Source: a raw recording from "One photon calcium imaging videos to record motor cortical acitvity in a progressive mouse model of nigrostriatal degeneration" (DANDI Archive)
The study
MitoPark mice gradually lose nigrostriatal dopamine neurons, a model of progressive parkinsonism. The authors imaged primary motor cortex (M1), contralateral to the dominant paw, at several ages in MitoPark and control mice during a reach-to-grasp task.

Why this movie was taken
It is one of many recordings in this longitudinal collection and was not chosen for its content. MitoPark mouse ncb2066, 16-week age point, freely moving; no reach times are given. Virally delivered CaMKII-GCaMP6f (brighter as calcium rises when a neuron fires) labels excitatory neurons, listed here as layer 5 corticospinal. The view is from the side through an implanted prism lens with a head-mounted one-photon microscope at 20 Hz. Left: fluorescence with out-of-focus glow; any blood vessels look dark. Right: local dF/F in the same field, field-wide changes removed and each pixel zeroed at its 25th percentile; active neurons appear as bright spots, but vessel edges can show with motion or width changes. The 171 frames (0 to 59.45 s) each average 7 raw frames (about 0.35 s), so fast events are blurred. The clip is an excerpt (raw frames 8815-10011 of 25009), with no motion or bleaching correction. Contrast is fixed; scale is not recorded; orientation may be rotated or mirrored.

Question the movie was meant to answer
Which M1 neurons are active, when and where, in a MitoPark mouse at this age during a reach-to-grasp session?

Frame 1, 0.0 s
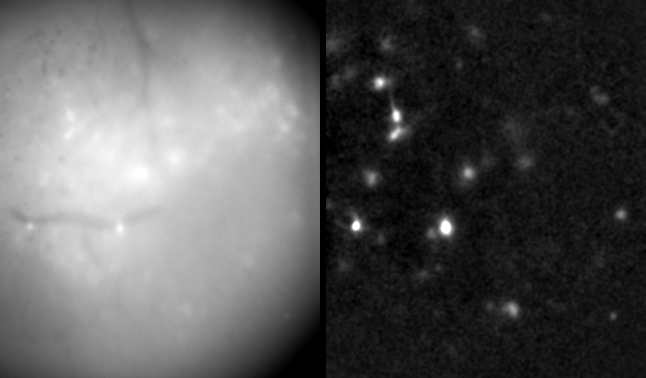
Pyramidal neurons of motor cortex, listed here as layer 5 corticospinal cells, carry M1 output toward the spinal circuits that move the forelimb. Each gathers input on its dendrites, including a long apical one climbing toward the pia, and fires when that input is strong enough. Spikes open voltage-gated calcium channels, so GCaMP6f brightens within a fraction of a second and then dims over one to a few seconds as calcium is cleared, more slowly after a long burst. In MitoPark mice, failing mitochondria progressively kill midbrain dopamine neurons. In other dopamine-depleted mice, this loss weakens thalamic excitation of M1 pyramidal tract neurons (PMC10446482), and blocking dopamine receptors within M1 changes pyramidal excitability directly (PMC8525657). The recording asks which cells still fire, and when, at 16 weeks.

At this moment a sparse subset is active: about ten cells stand clearly above their own baselines while most of the field is quiet. The two strongest lie along a dark blood vessel, but they are compact and also bright in the raw fluorescence, so calcium explains them better than a shifting vessel edge. In a close cluster of three, one soma sends out a thin lit process, probably its apical dendrite, so calcium is raised there too. These cells were already active when the excerpt began, so their onset and any link to a reach are unknown.

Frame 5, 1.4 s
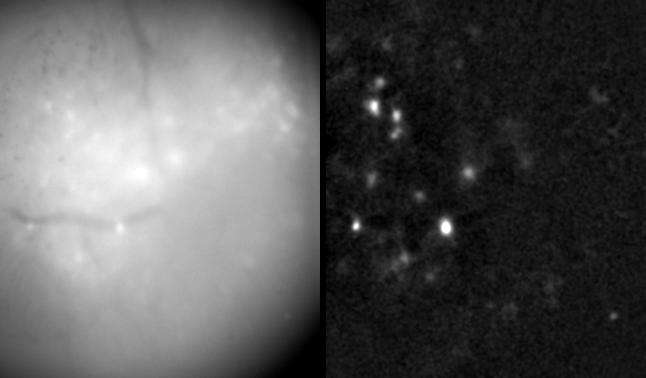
The active set is turning over: several neurons wind down while others start firing, so M1 output is passing between small subsets rather than rising or falling as a whole. The cluster of three dims steadily and the lit process fades with it, as expected if spiking has slowed or stopped and calcium is being cleared. Two cells farther from the cluster, one below the vessel and one toward the far edge, lose most of their signal in parallel within about a second.

Beside the cluster, a previously quiet neuron brightens by 0.3 s. From 1.0 s a stronger peak appears just next to it, leaving the first as a shoulder, so this is probably a second, overlapping cell joining in. Dimmer activity also emerges near and below the vessel.

The larger vessel-side cell looks unchanged only because the dF/F display is saturated. Its raw fluorescence peaks at 0.3 s and has lost about a seventh of its excess by 1.4 s, so its firing has probably slowed after a burst. Shared input or local excitation could drive such a handover; without behavioural timing, neither can be tied to a reach.

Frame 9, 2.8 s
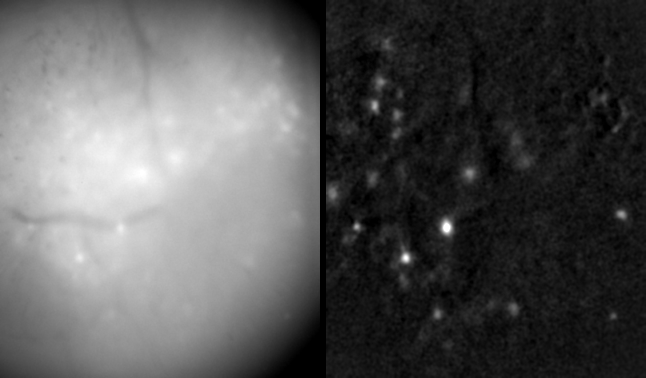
The handover continues: a pyramidal neuron below the vessel is now recruited strongly as the earlier group winds down. Its calcium climbs from a dim glow to near its peak within about 0.7 s, then holds with only a slight decline, which fits a burst of spikes followed by some continued firing rather than a single spike. A thin process running from the soma toward the vessel lights up with it. This is probably a dendrite in which back-propagating spikes, perhaps with local synaptic input, open calcium channels.

From about 2.1 s, more scattered cells join at the near edge and well below the vessel. Two of them, one far across the field and one well below the vessel, are the pair that faded in parallel at the start, and they now brighten together by 2.4 s despite lying far apart. Shared input could link them, although two joint episodes could still be coincidence. The others start at different times, which argues against one volley recruiting the whole network.

Meanwhile the upper group and the smaller vessel-side cell fade gradually, as falling spike rates and calcium clearance would predict. The larger vessel-side cell also dims in raw fluorescence, by about a third since its peak, behind the saturated display. Dark streaks along the vertical vessel probably reflect slight tissue movement, not inhibition.

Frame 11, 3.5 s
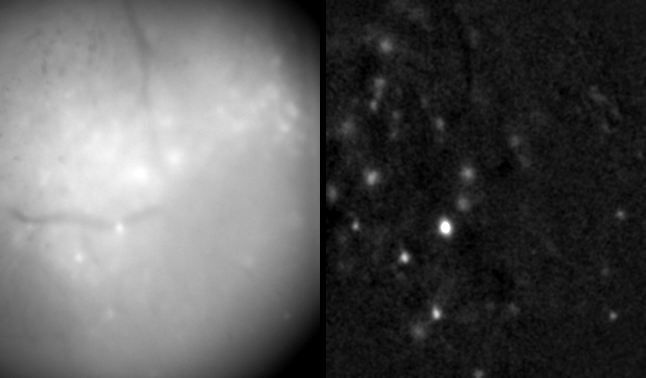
Recruitment is still passing through the network: the pyramidal neuron below the vessel is past its peak while others ramp up. Its soma dims but stays lit, whereas its thin process is nearly gone by 3.5 s. A thin dendrite has more membrane per volume, so pumps can clear its calcium sooner, although its weaker signal would also reach the noise first.

Farther below the vessel, the cell that joined late keeps brightening, suggesting added spikes, and a softer glow appears beside it, probably a second neuron. Another soft-edged cell emerges above the larger vessel-side neuron by 3.1 s and strengthens. One in the upper group climbs steadily too, and a new one appears nearby only at 3.5 s. Two cells across the field fade.

These opposing, staggered changes fit separate inputs to neighbouring cells better than a common drive. The larger vessel-side neuron outlasts this turnover because it fires again: behind the saturated display, its raw fluorescence stops falling and jumps by about a quarter by 3.5 s, as a fresh burst would predict. The vessel streaks weaken, as expected if tissue movement is settling.

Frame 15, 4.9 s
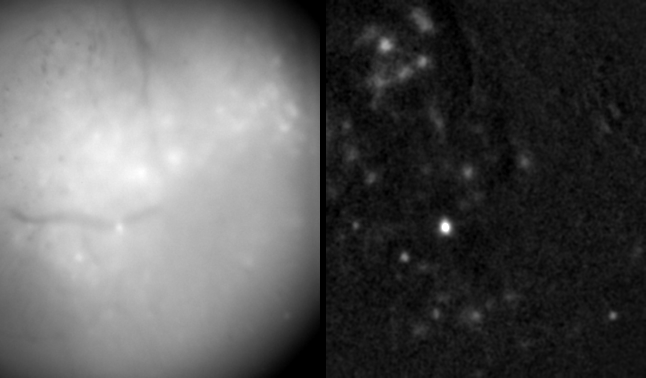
A local group of neurons now becomes active almost together, unlike the scattered handovers before it. In the tissue beside the vertical vessel, a row of connected spots emerges by 4.2 s, strengthens by 4.5 s and dims slightly by 4.9 s, while a compact neighbour brightens and stays bright. Shared input or local excitation could recruit such a group, though the row may include a lit dendrite rather than only somata. An elongated signal closer to the vessel also rises, but the adjoining dark band strengthens with it, so slight tissue movement may contribute there.

Elsewhere the earlier active set winds down. The neurons below the horizontal vessel dim over about a second, and the soft-edged cell above the large vessel-side neuron nearly disappears, consistent with reduced spiking and calcium clearance. That large neuron still saturates the display, but its raw fluorescence sinks by about a fifth after the 3.5 s burst, so calcium is being cleared there too. Two dimmer cells join separately, one across the field by 4.5 s and one well below the vessel by 4.9 s, so recruitment remains local rather than field-wide.

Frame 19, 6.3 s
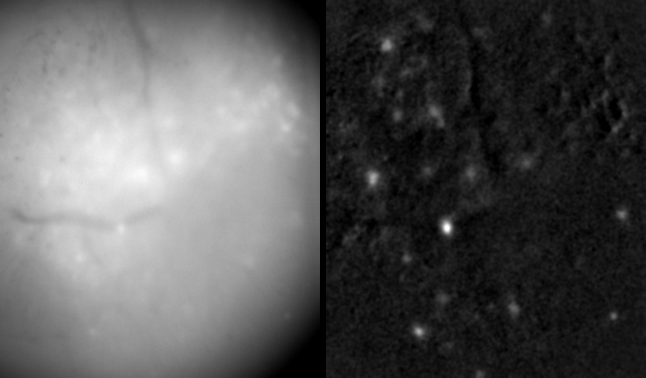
The locally recruited group beside the vertical vessel breaks up, and activity passes to widely separated neurons. The connected row fades over about a second while its compact neighbour dims only slightly, so the group started together but did not keep firing together. The elongated signal nearer the vessel peaks at 5.2 s, just as the dark band weakens. This makes calcium in a dendrite or overlapping cells likelier than the movement suggested earlier.

By 5.9 s, a neuron between the two vessels that had been dimming brightens again, suggesting a new burst of spikes. One well below the horizontal vessel rises around the same time, and the pair that relit together at 2.4 s, one at the far edge and one below the vessel, comes on together once more. Their third joint episode makes shared long-range input likelier than coincidence. Tissue movement also returns, with paired dark and bright edges at the vessel and among the far bright spots. The cells stay compact without dark partners, so calcium explains them better.

The large vessel-side neuron's saturated core shrinks because it really is declining: its raw fluorescence loses another quarter by 6.3 s, to about half of its first peak, although some focus change during the movement could add to this.

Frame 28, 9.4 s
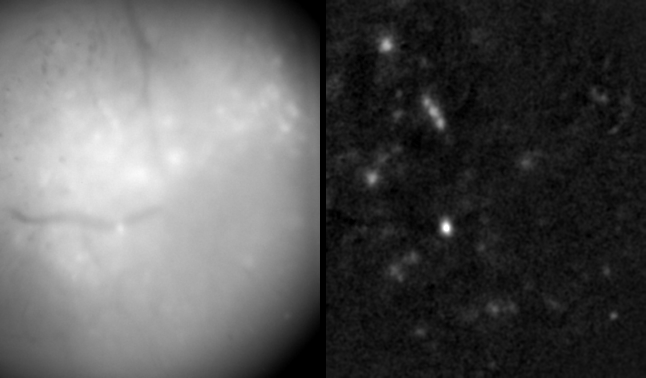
A small region beside the vertical vessel is recruited again, and its activity shifts along a row rather than rising and falling as one. The upper end brightens sharply by 7.0 s within a diffuse glow, probably from out-of-focus cells or processes. It dims by 7.7 s, then three linked spots stand out by 8.4 s. By 9.4 s the balance has moved toward the centre and lower end. A single back-propagating event should light a dendrite almost at once, so overlapping neurons firing at different times, or local dendritic calcium entry, fit better. A nearby neuron brightens at 7.7 s and two spots line up with it at 8.4 s, but all fade by 9.1 s.

Elsewhere, the neuron well below the horizontal vessel winds down, while a pair closer to that vessel becomes active by 9.1 s. The two distant cells that keep lighting together flare jointly again at 8.4 s. The uppermost neuron dims, then recovers, probably with renewed spiking.

The large vessel-side neuron continues to decline, reaching less than half of its starting raw excess between 7 and 9 s. At 9.4 s it turns upward by about a quarter, the likely start of a new burst. What looks like constant activity is therefore a series of bursts with partial calcium clearance between them.

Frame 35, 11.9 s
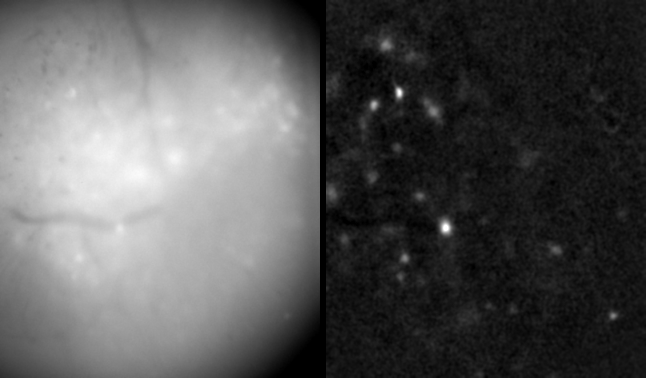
Two neurons to the side of the connected row fire strongly in sequence, so activity passes between near neighbours again. The first rises from a faint signal at 10.1 s to near its peak by 10.5 s, holds until 11.2 s, then declines. It lies where the second cell fired beside the upper cluster at 1.0-1.4 s, so this is probably that neuron's second burst. The other, quiet until now, appears at 11.2 s and is saturated by 11.9 s. This delay fits local excitation or separately timed inputs. A thin process lights with the second soma, probably a dendrite invaded by back-propagating spikes. The faint glow below the first cell emerges only as its soma dims, so it may belong to another cell.

The row fades along its whole length until 11.2 s, then brightens again mainly at its centre, which adds to the case for several independent sources. The neuron below the horizontal vessel that burst at 2 s peaks again near 10.5 s and decays slowly, while a short line of spots nearby lasts under a second. The two distant paired cells flash together once more at 11.2 s. The uppermost neuron and the one between the vessels wind down.

The large vessel-side neuron completes a burst, its raw fluorescence peaking at 10.1 s about half above the 9.1 s trough, and then declines by a fifth by 11.9 s.

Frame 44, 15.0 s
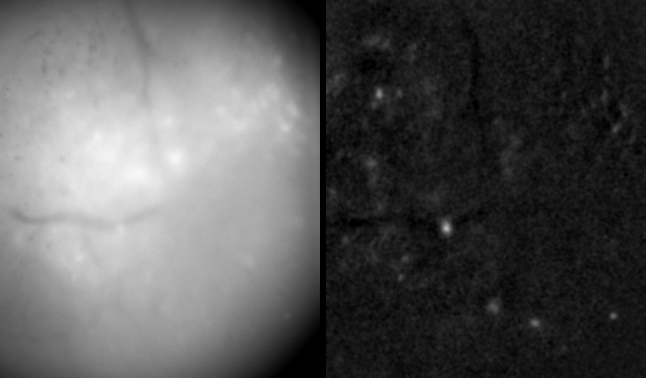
The upper network is quieting, and even the long-active large vessel-side neuron now winds down. Its signal leaves display saturation near 12.9 s, but its raw fluorescence falls smoothly through the whole interval and halves, with none of the upward steps that marked its earlier bursts. Spiking has therefore probably slowed or stopped, leaving calcium to be cleared. The neuron with the lit process fades over about two seconds and the row loses its remaining glow by 14.0 s, while cells below the horizontal vessel dim too. The spread of timings fits separate declines in firing, though a small focus shift with the returning tissue movement could add to the dimming.

Recruitment does not stop. A soft, elongated signal beside the large neuron appears at 13.3 s, then a cell farther below lights at 14.0 s, and two others still deeper in the field stand out by 15.0 s. This succession could reflect local excitation or separately timed inputs. In the upper group, a compact neuron emerges at 14.7 s and strengthens, so some cells there are still being driven.

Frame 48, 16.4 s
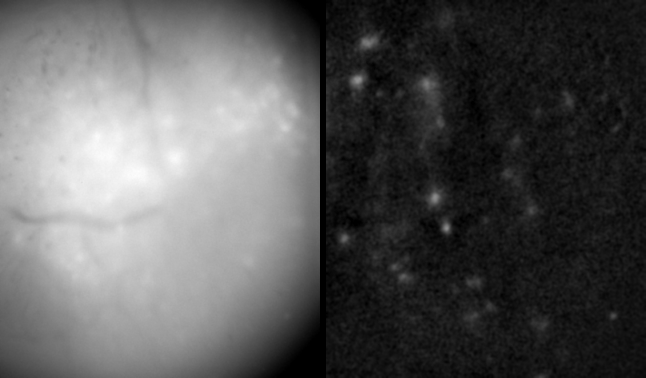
The upper network is active again, so its quieting was only a pause. The compact upper neuron fades by 15.7 s, while a neighbour appears abruptly at 16.1 s and keeps strengthening. A soft-edged cell just beside the now dim uppermost neuron also brightens by 15.7 s; it is displaced from that neuron, so a different cell is active.

A neuron across the horizontal vessel from the large one starts at 15.4 s and climbs for about a second, consistent with repeated spikes. A diffuse, elongated glow beside the vertical vessel rises with it and tapers toward that soma, perhaps from its apical dendrite or a bundle of out-of-focus dendrites. By 16.4 s, however, the glow's middle weakens while its upper end sharpens into a bright spot and the soma still climbs, so other cells probably contribute. The upper neighbour, this spot and the soma climb in parallel although they lie far apart, which hints at shared input.

The large neuron keeps dimming even as the movement-related vessel shadow weakens, which favours falling spiking over a focus shift. Deeper in the field, the two recently recruited cells dim while fainter neighbours emerge, and an edge cell below the vessel strengthens.

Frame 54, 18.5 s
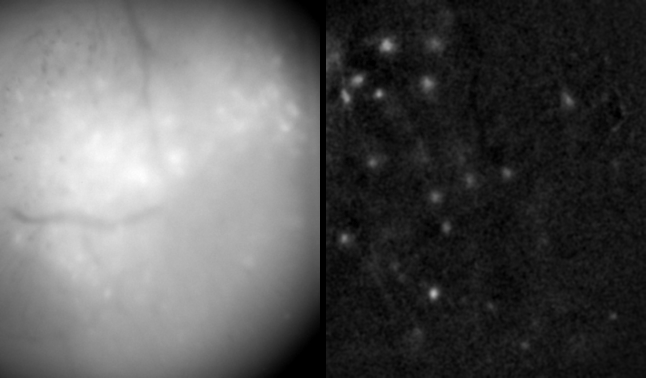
A cluster of upper neurons is being recruited one after another, while the cells that restarted this region wind down. The neighbour that appeared at 16.1 s peaks at 17.1 s and then declines. Close by, the compact neuron last seen near 15.0 s fires again at 17.8 s and peaks at 18.2 s, just as an elongated signal, perhaps a soma with a process, emerges beside them and strengthens. Above, the soft-edged cell fades while the true uppermost neuron, active through the first 12 s, flickers at 17.1 s and rises sharply after 17.8 s. Local excitation or staggered inputs could both produce this sequence.

The glow beside the vertical vessel loses its tail by about 17.8 s, leaving a round upper spot that outlasts it. That spot is probably a separate soma. It, the neighbour and the neuron once thought to own the glow all peak near 17.1 s, so these distant cells rose and turned over together. Shared input explains this well, though a dendritic contribution to the glow remains possible.

Well below the horizontal vessel, a neuron climbs from 17.1 s to 18.5 s and becomes visible in raw fluorescence, suggesting sustained spiking. The large vessel-side neuron keeps dimming.

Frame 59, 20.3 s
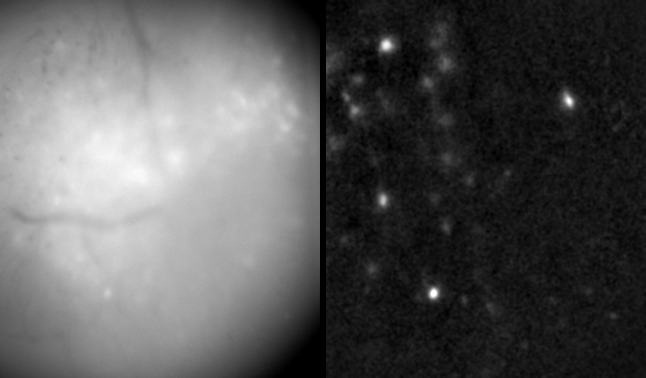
Several scattered neurons now fire hard together while the upper cluster hands activity on. The uppermost neuron, a cell far across the field and the one well below the horizontal vessel all climb over about a second toward display saturation by 19.9 s, which suggests sustained spiking. Shared long-range input could drive all three, but their different starting times leave coincidence open.

In the cluster, the elongated signal sends up a thin lit line at 18.9 s, supporting a soma with a dendrite. The line fades by 19.6 s while the soma stays lit. Below it, another cell appears at 19.6 s and strengthens as the first declines.

A neuron just above the horizontal vessel fires abruptly, faint at 19.6 s but bright by 19.9 s. Below the vessel, a soft-edged cell and a small spot light only briefly. Beside the vertical vessel, a column of soft glows forms by 20.3 s as the movement shadow has faded, so calcium in out-of-focus cells or apical dendrites is likelier than motion.

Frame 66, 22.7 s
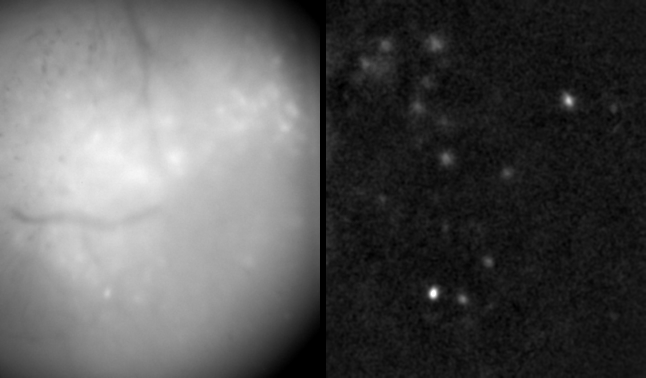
Most of the neurons that fired hard together now wind down separately, while two distant cells last longest, so their overlap did not persist as a shared state. The neuron just above the horizontal vessel loses most of its signal between 20.6 s and 21.7 s, as a short burst followed by calcium clearance would predict. The uppermost neuron fades more gradually, probably as spiking tapers. The neuron well below the vessel stays saturated on the display; its raw fluorescence climbs without a break until 21.7 s, so it kept firing until then, and it has begun to fall by 22.7 s. The one far across the field peaks near 21 s and is down by about a quarter, so its burst is also ending.

The column beside the vertical vessel does not act as a unit. Its lower cell rises sharply to a peak near 21.2 s, then decays slowly while the glows above it fade, which favours several neurons over one shared dendrite.

Recruitment continues at lower strength: two cells near the saturated deep neuron by 21.7 s, one across from the column by 22.4 s, then upper cells and a diffuse, probably out-of-focus glow by 22.7 s. These staggered onsets again fit separately timed inputs or local excitation.

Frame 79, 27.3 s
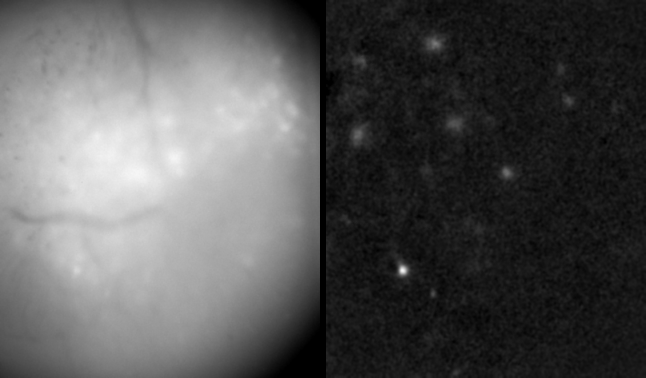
The network passes through a lull and then restarts, with different neurons carrying the strongest activity. The saturated deep neuron fades over about four seconds, halving in roughly 2.5 s where earlier brief bursts here halve in 1 to 1.5 s. Its smooth fall therefore looks mostly like slow calcium clearance after heavy firing, with at most a little tapering of spikes. The far neuron dims over a similar period. An upper neuron flares beside a diffuse glow, peaks near 23.8 s and decays. It and brief foci near the column fade, leaving few strong signals by 25.9 s, though the cell beside the vertical vessel's upper end stays active.

Below the horizontal vessel, a neuron appears at 26.6 s and is near saturation by 27.3 s, also standing out in raw fluorescence. A faint process extends from it toward the vessel, probably a dendrite entered by back-propagating spikes.

Two soft signals on the same side of the vertical vessel, one next to it and one well away, were both lit at 24.1 s and return together at 27.3 s after nearly vanishing. This repeated pairing hints at shared input, but the first time one brightened earlier, and two episodes could still be coincidence.

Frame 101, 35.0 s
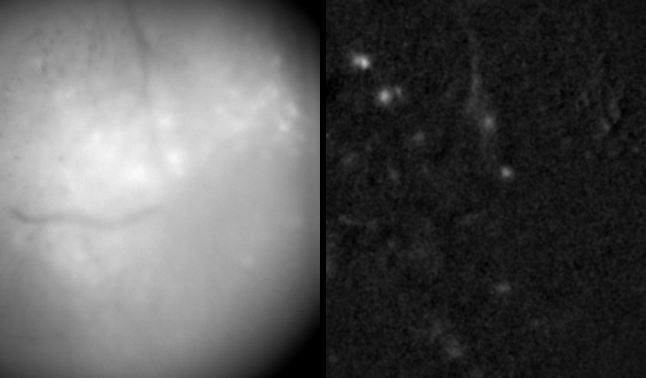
The restart does not build into a broad active state: one upper neuron sustains strong firing while others join briefly. The cell that restarted activity below the horizontal vessel falls to about half by 28.7 s and keeps fading, consistent with a short burst and calcium clearance. In contrast, the upper neuron appears beside a softer glow by 29.4 s, stays near or at saturation through 33.6 s and stands out in raw fluorescence. There it climbs in two steps, to 30.4 s and again to 32.2 s, so repeated spiking is likely. As it dims by 35.0 s, the softer glow shows again as a shoulder, probably an overlapping cell.

Nearby, a small spot with a faint process lights at 31.5 s and peaks at 31.9 s. Its position and process match the second cell of the 11-12 s sequence, so that neuron has probably fired again. A larger neuron beside it follows by 33.6 s. Both remain visible at 35.0 s, which fits local excitation or staggered inputs. Deeper cells take brief turns.

The compact spot across the vertical vessel bursts three times, near 28.5, 31.5 and 34.6 s, with partial clearance between, which only calcium explains well. The long streak along the vessel itself goes with a gradual loss of vessel contrast in raw fluorescence, so narrowing of the vessel or a slow focus drift is likelier than sideways movement.

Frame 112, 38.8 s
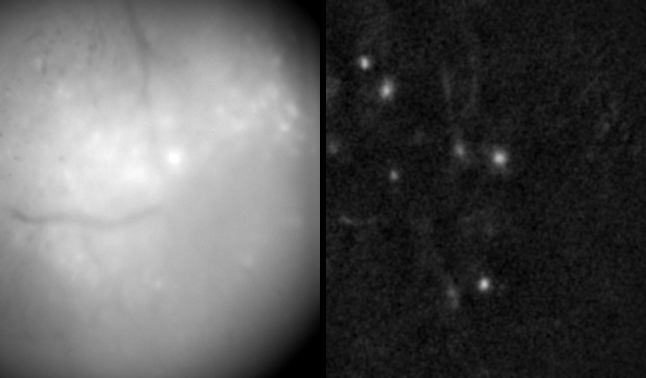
Activity dips again around 36.4 s and then restarts in several places, with neighbouring neurons taking over from one another. The upper pair and the compact cell beside the vertical vessel dim first, and an edge neuron lights only briefly at 35.7 s. Movement edges strengthen at the far spots during the dip, so a small focus shift may add to it.

By 37.1 s, a neuron between the vessels and a short row of cells well below the horizontal vessel become active. Within the row, the initially strongest cell fades while its neighbour climbs through 38.8 s, which fits local excitation or separately timed inputs to distinct cells. Beside the vertical vessel, a diffuse glow at 37.4 s gives way to a strong, compact soma that climbs through 38.8 s, suggesting repeated spiking. Another soma nearer the vessel rises with it. The faint line above that soma could be its apical dendrite, although a similar vessel-edge streak leaves movement possible.

The upper pair brightens again by 38.8 s; the lower signal is slightly displaced, so an overlapping neuron has probably joined.

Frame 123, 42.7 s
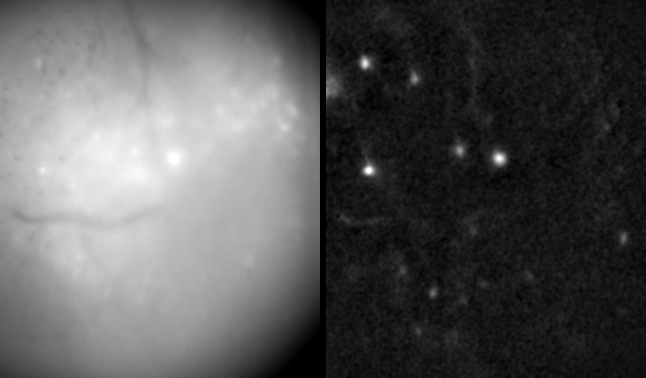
Two neurons now sustain strong firing while activity keeps changing hands around them. The compact soma beside the vertical vessel climbs to saturation by about 40.6 s and stays strong apart from a brief dip near 42.3 s, so repeated spiking is likely. The upper pair uncouples: one cell peaks near 40.2-40.6 s and then dims, still clearly active, while its partner fades throughout. The cell lighting near that partner is displaced, so it is probably a different neuron.

The soma nearer the vertical vessel rises, then declines after 41.3 s. By 40.2 s its line reaches the soma, lies beside the vessel rather than along it and persists as movement edges weaken. This favours an apical dendrite over movement.

Well below the horizontal vessel, the climbing cell fades from 39.5 s as another takes over, peaking near 40.9 s. It sits exactly where the deep neuron fired from 17 to 22 s, so this is probably that neuron's second bout. Between the vessels, a neuron fires abruptly from 42.3 s with a thin process lit, probably a dendrite invaded by spikes. The displaced upper cell starts at that same moment, and so does one at the far edge. Such a joint onset of widely separated cells fits shared input better than local excitation.

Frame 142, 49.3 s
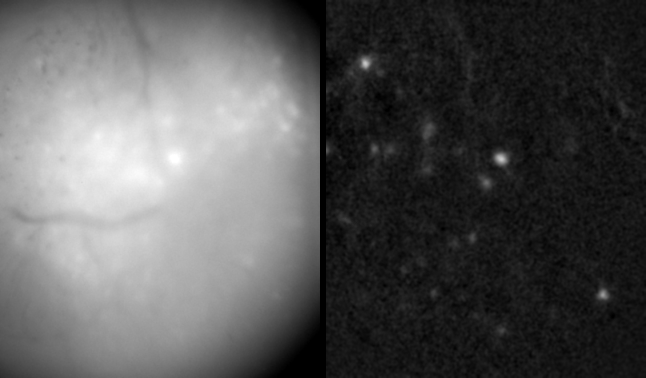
The two sustained neurons are re-excited together, then tire separately while activity passes among weaker, mostly brief partners. Both had dipped by 42.3 s and both rebound by 43.0-43.4 s, as two neurons below the horizontal vessel climb to a peak near 44.1 s. Shared input could explain this near-joint rise. Both lower cells lie where neurons fired at 27 and 30 s. After that the pair parts: the compact soma beside the vertical vessel stays saturated until about 46 s and then shrinks steadily as spiking probably tapers, while the upper neuron dips at 45 s and flares again at 46.2 and 48.3 s, each time less strongly. Slight tissue displacement at 49.3 s may add to the final dimming.

The abruptly firing neuron between the vessels loses about half of its signal, and its lit process, within a second of its peak, consistent with a short burst and calcium clearance.

Between the vessels, a soma appears by 46.2 s, a softer one by 47.2 s, then a cell beside the sustained soma by 48.3 s and a short column of glows by 49.3 s. Local excitation or staggered inputs fit this sequence. Far across the field, a neuron active from 47.2 s keeps firing, so recruitment remains distributed.

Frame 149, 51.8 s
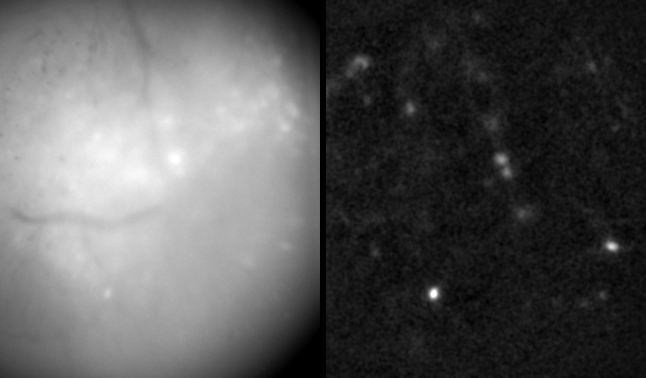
The sustained neurons dim and two cells, far apart, become the strongest. Well below the horizontal vessel, one neuron climbs from a faint signal at 49.7 s to saturation by 51.8 s and stands out in raw fluorescence, so repeated spiking is likely. It lies where the deep neuron fired at 17-22 s and again near 41 s, so the same cell is probably being recruited for a third time. The far neuron that had kept firing fades, while another in that far part of the field, quiet until now, appears at 51.1 s and rises steeply. The second starts about a second after the first, so separately timed inputs fit better than one shared volley.

Beside the vertical vessel, the sustained soma keeps dimming as a close neighbour emerges from 50.0 s and nearly matches it by 51.4 s; the cell on its other side fades. Softer glows then form above and below this pair. Their staggered timing favours several neurons, perhaps locally excited, although a faint line at 50.4 s could be a dendrite.

The upper neuron's compact signal turns into a displaced arc from 50.4 s, probably overlapping neighbours. These changes outlast the movement edges, which weaken by 51.4 s.

